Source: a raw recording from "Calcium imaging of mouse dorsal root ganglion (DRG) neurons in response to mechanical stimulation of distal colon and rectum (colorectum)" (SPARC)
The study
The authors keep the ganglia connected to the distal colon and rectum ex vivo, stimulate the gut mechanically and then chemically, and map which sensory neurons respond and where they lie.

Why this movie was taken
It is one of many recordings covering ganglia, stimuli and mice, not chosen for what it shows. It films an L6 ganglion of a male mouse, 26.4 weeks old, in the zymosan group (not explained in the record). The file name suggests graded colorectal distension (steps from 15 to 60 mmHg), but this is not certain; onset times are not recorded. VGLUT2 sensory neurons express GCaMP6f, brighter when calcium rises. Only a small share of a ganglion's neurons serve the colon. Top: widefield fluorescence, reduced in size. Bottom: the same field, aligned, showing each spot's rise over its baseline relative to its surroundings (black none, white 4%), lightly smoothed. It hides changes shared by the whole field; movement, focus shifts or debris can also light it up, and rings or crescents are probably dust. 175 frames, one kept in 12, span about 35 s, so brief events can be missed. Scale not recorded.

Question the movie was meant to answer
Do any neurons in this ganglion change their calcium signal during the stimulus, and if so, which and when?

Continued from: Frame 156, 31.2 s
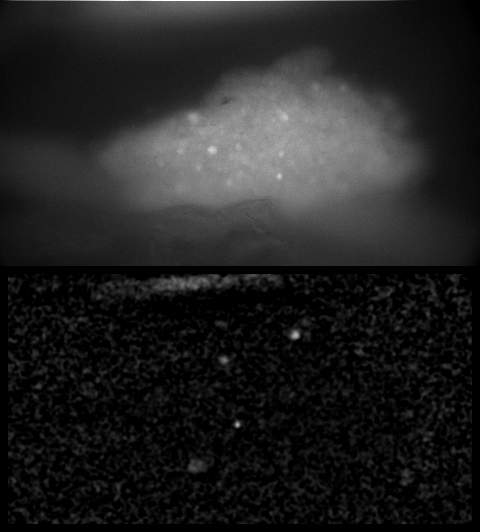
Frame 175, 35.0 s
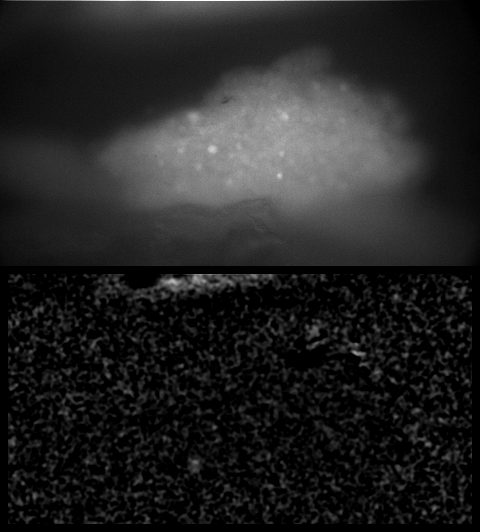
The paired discharge ends and the ganglion's neurons fall silent. The upper-edge neuron's calcium is lost by 31.8 s, so it had probably stopped spiking near 31.2 s. The upper-left cell fades by about 32.4 s. The small cell left of centre dims, gives one more small rise at 32.0 s and is nearly gone at 32.6 s. From 33.0 to 34.4 s no neuron is clearly active.

The upper-right cell's four periods of firing began near 6.9, 13.1, 19.3 and 25.7 s, so a continuing rhythm would have produced another near 32 s. Its absence fits a stimulus that has finished: the published protocol has exactly four pressures, each held for 5 s (PMC6513768), and a cycling pump or a contraction rhythm would not be expected to stop there. The band outside the ganglion persists through this silence, so that signal alone does not mean afferents are being driven.

At 35.0 s streaks beside a dark zone return at the upper-right margin where they lay at 0.4 s, probably local movement, and the lower-margin patch returns with them, weakening its case as a neuron. Without a pressure trace the steps are inferred, but the regular onsets, the held tissue shifts and the growing responses make the upper-right and upper-edge cells probable distension afferents.

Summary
DRG sensory neurons can turn stretch of their gut endings into spikes; when these invade the soma, calcium enters and GCaMP6f brightens. Here two kinds of activity overlap while most of the ganglion stays steady. First, several neurons fire irregularly, starting before any tissue movement: an upper neuron (1.2 to 3 s), a small cell left of centre and a lower neuron (from about 2.2 s), and a central neuron (about 3 to 9 s, again at 10.5 to 11.5 s). Some burst again later. Second, an upper-right neuron fires in four regular periods, about 6.9 to 11.3, 13.1 to 17.5, 19.3 to 24.5 and 25.7 to 31 s, with mean rises of roughly 0.7, 1.5, 2.7 and at least 3.3%. An upper-edge neuron joins in the last three and a cell beside it mainly in the fourth. The ganglion is tugged as periods two to four begin and is held displaced through the last two, for just under five seconds each. No neuron is clearly active from 33.0 to 34.4 s.

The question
Yes. About eight neurons probably change their calcium signal, and two or three of them do so with a timing that fits the stimulus. Four periods about 6.3 s apart match the laboratory's published protocol of four pressures, each held for 5 s (PMC6513768). Cells at the same sites fire in the same four-period pattern in this ganglion's two other distension recordings, but not in a mucosal shear recording. Their calcium also dips, rebounds and outlasts tissue shifts, so motion does not explain it. The upper-right and upper-edge cells are therefore probably colorectal distension afferents. The early central, upper, lower and left-of-centre cells do not follow the periods, and at least two of them also fire during shear; they may be spontaneously active or serve other inputs. Marginal spots that follow the displacement are unconfirmed. No pressure trace is available, so step pressures and thresholds remain inferred.

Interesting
1. The upper-right cell responds in all four periods, the upper-edge cell from the second and its neighbour strongly only in the last. If pressure rises from 15 to 60 mmHg, this could be recruitment by threshold, a low-threshold afferent followed by higher-threshold ones. Confidence is high that the periods are stimulus-linked, moderate for thresholds: the upper-edge cell showed a weak first response in one other recording, and pressure and order are confounded. Record pressure and give the steps in random order.

2. The tugs begin within about 0.4 s of firing and the firing ends near the release, so one pressure change probably both pulls the nerve and stretches the endings. Gut contraction is a weaker explanation, since the published bath contains nifedipine and the pattern stops after four periods. In the last one the upper-edge cell outlasts the release by about 0.6 s, perhaps an after-discharge. Confidence is moderate. Add a calcium-insensitive marker and compare firing with movement at full frame rate.

3. The central neuron fired for about six seconds, then only about one, and neither burst matches a period. Ongoing firing of this kind might reflect sensitised afferents in a zymosan-treated mouse, or neurons that do not serve the colon. Confidence is low. Record long unstimulated baselines in zymosan and control mice, with retrograde labelling from the colorectum.

